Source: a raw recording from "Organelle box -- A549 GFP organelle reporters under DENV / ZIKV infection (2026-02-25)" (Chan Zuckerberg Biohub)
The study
Live A549 human lung adenocarcinoma cells, each well carrying one GFP-tagged organelle marker, were imaged in 3D every 6 h on a spinning-disk confocal in two uninfected wells, a Dengue-virus well and a Zika-virus well. The collection allows organelle reporters and label-free cell structure to be compared across these conditions.

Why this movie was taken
It is one of 8 Zika fields with the NCLN marker, all from well D3; fields of one well may overlap and are not independent replicates. It was not chosen for what it shows and may be uneventful. Left: GFP-tagged NCLN, marking endoplasmic reticulum, as a maximum projection that may not span the cells' whole depth (gamma 0.7, fixed contrast; the brightest parts can saturate). Right: label-free phase of the same field, one plane. Scale 0.352 µm per pixel. There are only 4 frames, at 0, 6, 12 and 18 h after the first; filming began a few hours after virus was added, dose not given. No channel reports which cells are infected. Cells can move, divide or detach unseen between frames. Bleaching, drift and focus are uncorrected.

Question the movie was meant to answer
In a well given Zika virus, do the ER reporter's brightness and distribution, and the cells' shape and number, change over 18 h, and if so how?

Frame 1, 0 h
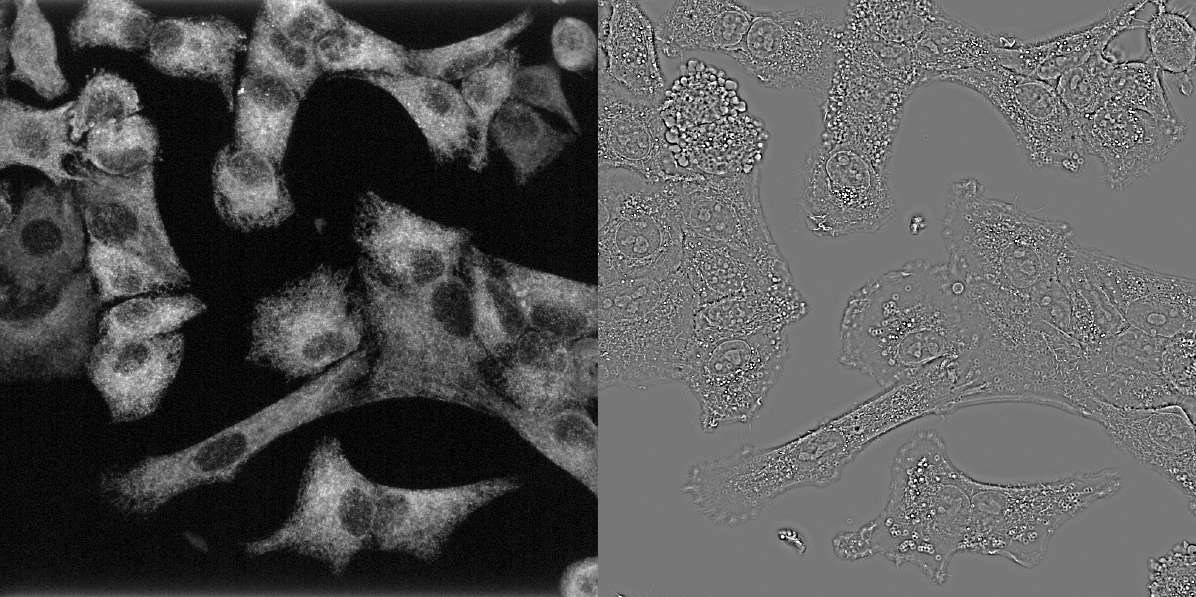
These A549 cells are exposed to a virus that depends on the organelle tagged here. NCLN (nicalin) is an ER membrane protein; in other work it belongs, with TMEM147 and NOMO, to a complex that joins ribosomes at the translocon during synthesis of multi-spanning membrane proteins (PMC7505659). Zika translates its polyprotein at the ER and folds that membrane into replication compartments, in other cell types concentrating ER beside the nucleus (PMC10754076, PMC7708840). The experiment asks whether such remodelling, or a change in NCLN abundance, becomes visible over 18 h, and whether cells round up or die.

At this point, a few hours after virus addition, most cells look structurally intact. They are flat and adherent, in loose groups with open substrate between them. Their ER runs from the nuclear envelope outward, dense where the cell is thick around the dark nucleus and opening into a lacy network at the thin margins. Reporter level differs between neighbours, with large cells at the left notably dim, probably reflecting expression or thickness.

Phase shows refractile granules or vacuoles clustered near several nuclei, and a heavily blebbed mass in the upper left group. In the ER channel that mass is two closely pressed cells, each with a nucleus and filled ER, so they are probably alive and blebbing while rounded, perhaps after a recent division. Neither feature identifies infection: uninfected fields at the same time also contain granular and blebbed cells. This is a mixed baseline of unknown infection status.

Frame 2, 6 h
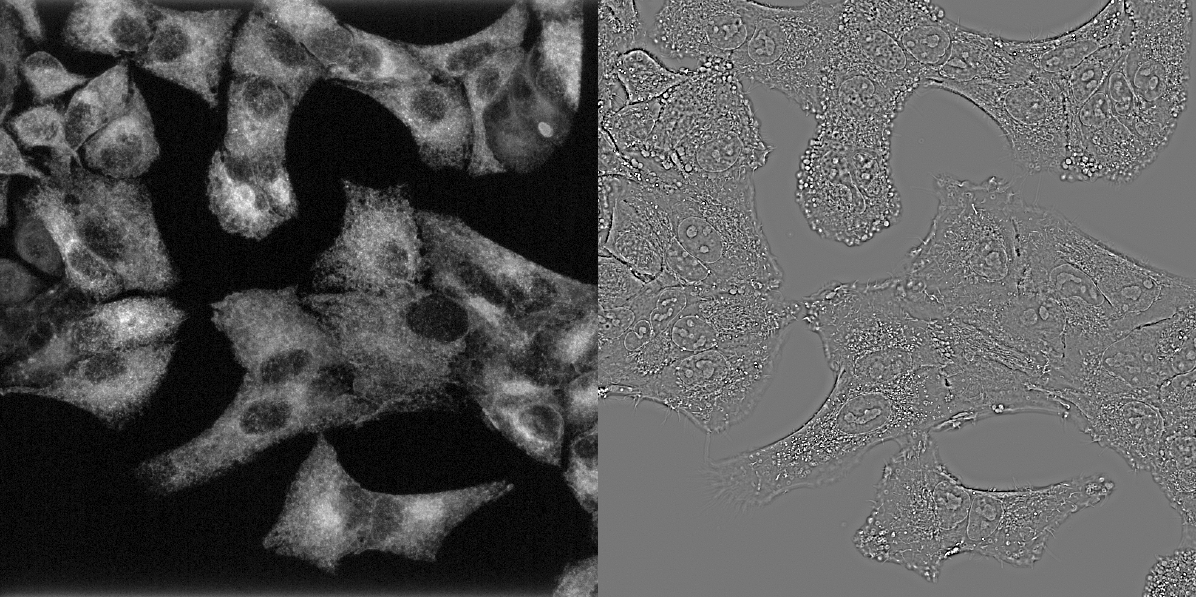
Most cells are still migrating and spreading, with no field-wide sign of virus-induced collapse; cells now cover about 73% of the field, up from 68%. The isolated central cell has closed its gap with the spindle-shaped cell below; its ER is dimmer and more even, probably because the cell flattened rather than lost NCLN. The rounded cell near the upper right edge appears to have spread.

In a minority of cells the ER has become more concentrated beside the nucleus: in the lower pair, as a bright mass on each cell's outer side; in the lobe at the top centre, where two nuclei now lie side by side, each with its own mass; and in several cells of the left and right-central groups, as bands or caps. Early Zika remodelling could gather ER this way, but so could local thickening, recent division or crowding. The large dim cells at the left have changed differently: smaller cells lie there now, with reporter-poor pockets and a few faint compact globules. A dim upper right cell also holds a compact bright body of unknown nature.

The vacuoles in the central and lower cells have largely cleared or left the phase plane, weakening them as a sign of progressive damage. The two blebbed upper-left cells appear to be still in place but flatter, with intact nuclei and only small blebs left along their edge. Their blebbing was therefore probably a reversible, rounded state rather than death.

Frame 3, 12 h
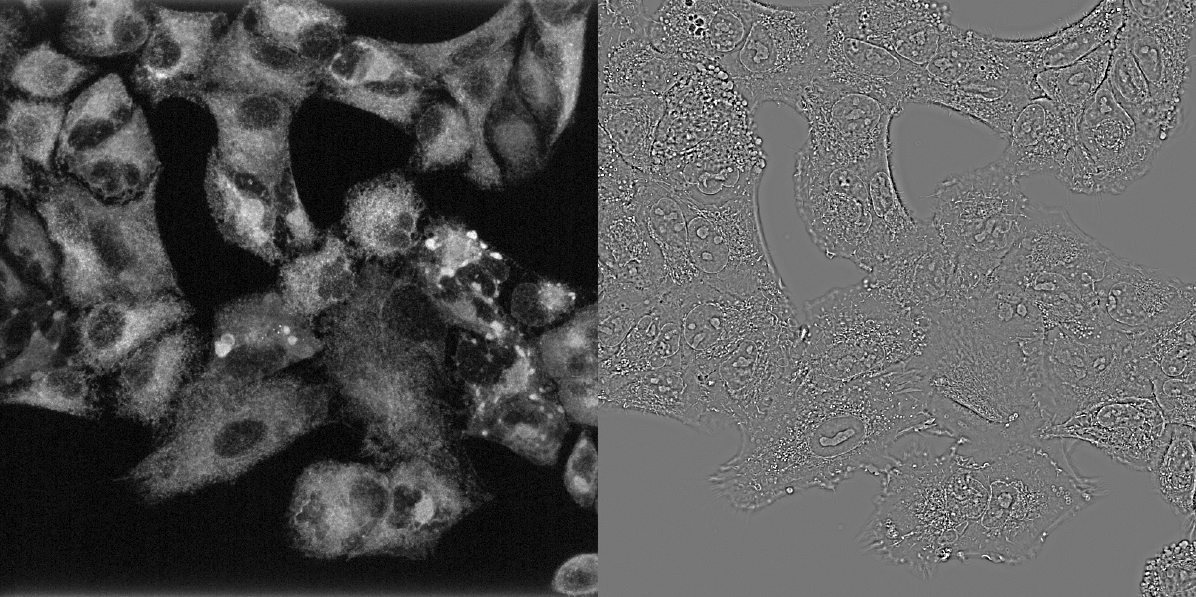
The ER is now reorganising sharply in a subset of cells. In the right-central group, NCLN has gathered into bright, compact bodies beside reporter-poor pockets, where at 6 h the ER was a fine network with bands beside some nuclei. The cell above the spindle-shaped cell has a smoother, dimmer signal with a few globules, one of them ring-like, while the spindle-shaped cell keeps an ordinary reticulum. The dim left cells keep their pockets and small globules, so this form did not arise in one place only. Such unevenness argues against a field-wide imaging change.

Dense masses also sit beside nuclei in both cells of the top-centre lobe, in cells along the top edge and in the right cell of the lower pair; the left cell's earlier mass has dispersed, so the 6 h concentrations were not all lasting.

Zika-driven membrane remodelling, in cells infected at different times, probably fits best, but ER stress, ER-phagy or reporter clustering could look similar. Phase shows most of these cells still flat and attached, so the ER changes without widespread rounding. The upper-left pair is heavily blebbed again, although its ER and nuclei persist. Cells now cover about 80% of the field, so spreading continues, and the cell at the top of the central group seems to have become two, probably by division.

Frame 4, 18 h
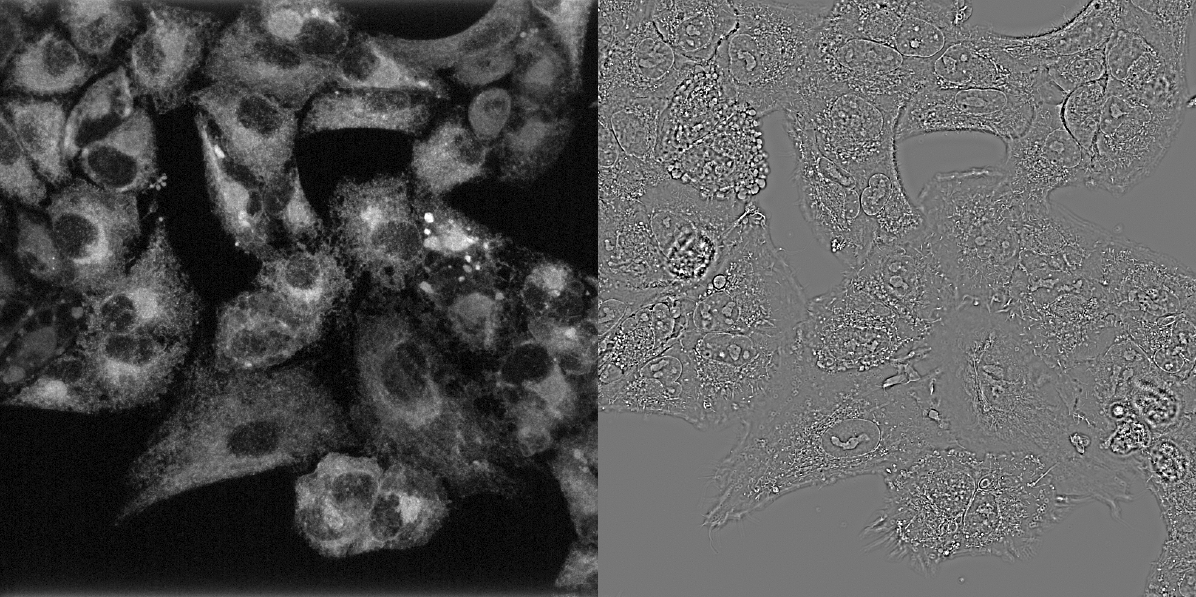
ER gathering beside the nucleus has now spread to more cells, while the reporter dims overall. The cell at the top of the central group, evenly reticular at 12 h, has built a bright mass against its nucleus while its thin margin stays lacy; the small cell beside it has a bright crescent, and several left-group cells show similar caps. The right cell of the lower pair keeps its mass. This spread is what staggered Zika replication would probably produce, though crowding, which thickens the cell around the nucleus, could contribute. Mean NCLN signal over the cells falls by about 12% since 12 h although they have hardly spread further, so thinning alone is a poor explanation; reduced synthesis or increased turnover is possible.

The globular phenotype has not simply progressed: the upper right-central cell keeps compact NCLN bodies, and the dim left cells keep small ones, but in the rest of the right-central group they are fewer and the signal smoother. In other work on Zika-infected HeLa cells, several scattered ER clusters form first and most then disappear as one perinuclear compartment is established (PMC10754076), so fewer bodies need not mean recovery. Where the globule-bearing cell sat above the spindle cell, reticulum now predominates, suggesting recovery or replacement.

Phase shows the upper-left pair still densely blebbed, and new refractile, rounded bodies at left and lower right, probably dying or dead cells; the left one lies over a flat cell whose nucleus and ER look intact. Most cells remain attached, with the spindle cell's ER ordinary. Matched uninfected fields lack such globules and dim little if at all, which supports a viral effect, but no viral marker shows which cells are infected.

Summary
NCLN lies in the ER membrane, where other work places it in machinery for making multi-spanning proteins. Zika makes its polyprotein and builds its replication compartments on the same membrane. At 0 h most of these A549 cells were flat and attached, with ER dense around the nucleus and lacy at thin margins. By 6 h a minority, including both cells of the lower pair, held concentrated NCLN beside the nucleus, though the left cell's mass later dispersed; dim cells at the left already had reporter-poor pockets and faint globules. At 12 h the right-central cells gathered NCLN into bright bodies beside reporter-poor pockets. By 18 h those bodies were fewer and in that group restricted mainly to the upper cell, while juxtanuclear masses had appeared in more cells and the reporter had dimmed. The spindle-shaped cell spread but kept an ordinary reticulum. Cells meanwhile migrated and closed gaps; a few rounded, refractile bodies appeared at 18 h. The ER response was uneven. Scattered bodies giving way to juxtanuclear masses resembles the convergence of Zika ER clusters in HeLa cells (PMC10754076), so a viral cause is probable but not shown cell by cell.

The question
Partly answered. ER distribution changes in a subset of cells: juxtanuclear masses from 6 h, globules most prominent at 12 h, and more masses but fewer globules at 18 h. Areas well above their local surroundings rise from about 1.8% to 4.4% of cell area; in three uninfected fields they end at 1.4–2.5%, so crowding makes some but fewer. Mean reporter brightness over the cells falls by about a fifth in 18 h. It changes by −2% to +19% in the uninfected fields, which also spread, but falls by about a quarter in one Dengue field. Bleaching and spreading alone therefore explain it poorly, although well differences, thickness and projection depth prevent equating it with NCLN loss. Most cells stay attached and flat, although the spindle cell broadens, the ER of the lower pair becomes more compact, and some bodies round at 18 h. In other A549 cultures, rounding measured by impedance began about 24 h after Zika infection (PMC9431523), so late, sparse rounding is plausible. Cell cover grows from 68% to about 80% by 12 h, then stalls. Nuclei counted roughly by eye rise from the mid-thirties to the mid-forties, so there is no net loss, but entry, exit and overlap make the number uncertain. Comparison supports an effect of the virus well; infection staining and independent wells are needed to attribute it to Zika.

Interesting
First, globules cluster in neighbouring right-central cells at 12 h and decline by 18 h. They could be Zika ER clusters before they converge, aggregated reporter, ER whorls or ER-phagy intermediates, perhaps spreading with local infection. The clustering is clear and the uninfected fields examined show nothing like it; the cause is not clear. Imaging every 10 min with a lysosome marker and a second ER protein, then staining for viral NS3 or double-stranded RNA, would separate these.

Second, at 18 h the lower pair's NCLN is compact although phase shows fringed, attached margins beyond it. ER may be withdrawing from the periphery without loss of adhesion; thin, dim ER could mimic this. I am moderately confident. Microtubule labelling and a membrane marker would test it.

Third, two adjoining upper-left cells bleb heavily at 0 h, flatten with few blebs at 6 h, and bleb again at 12 and 18 h, with nuclei and ER present throughout. They are probably the same pair, so blebbing here is a reversible state and not a death signal; an uninfected cell also stays blebbed for 18 h. Confidence is moderate because 6 h gaps could hide replacement. Frequent tracking with a death dye would decide.

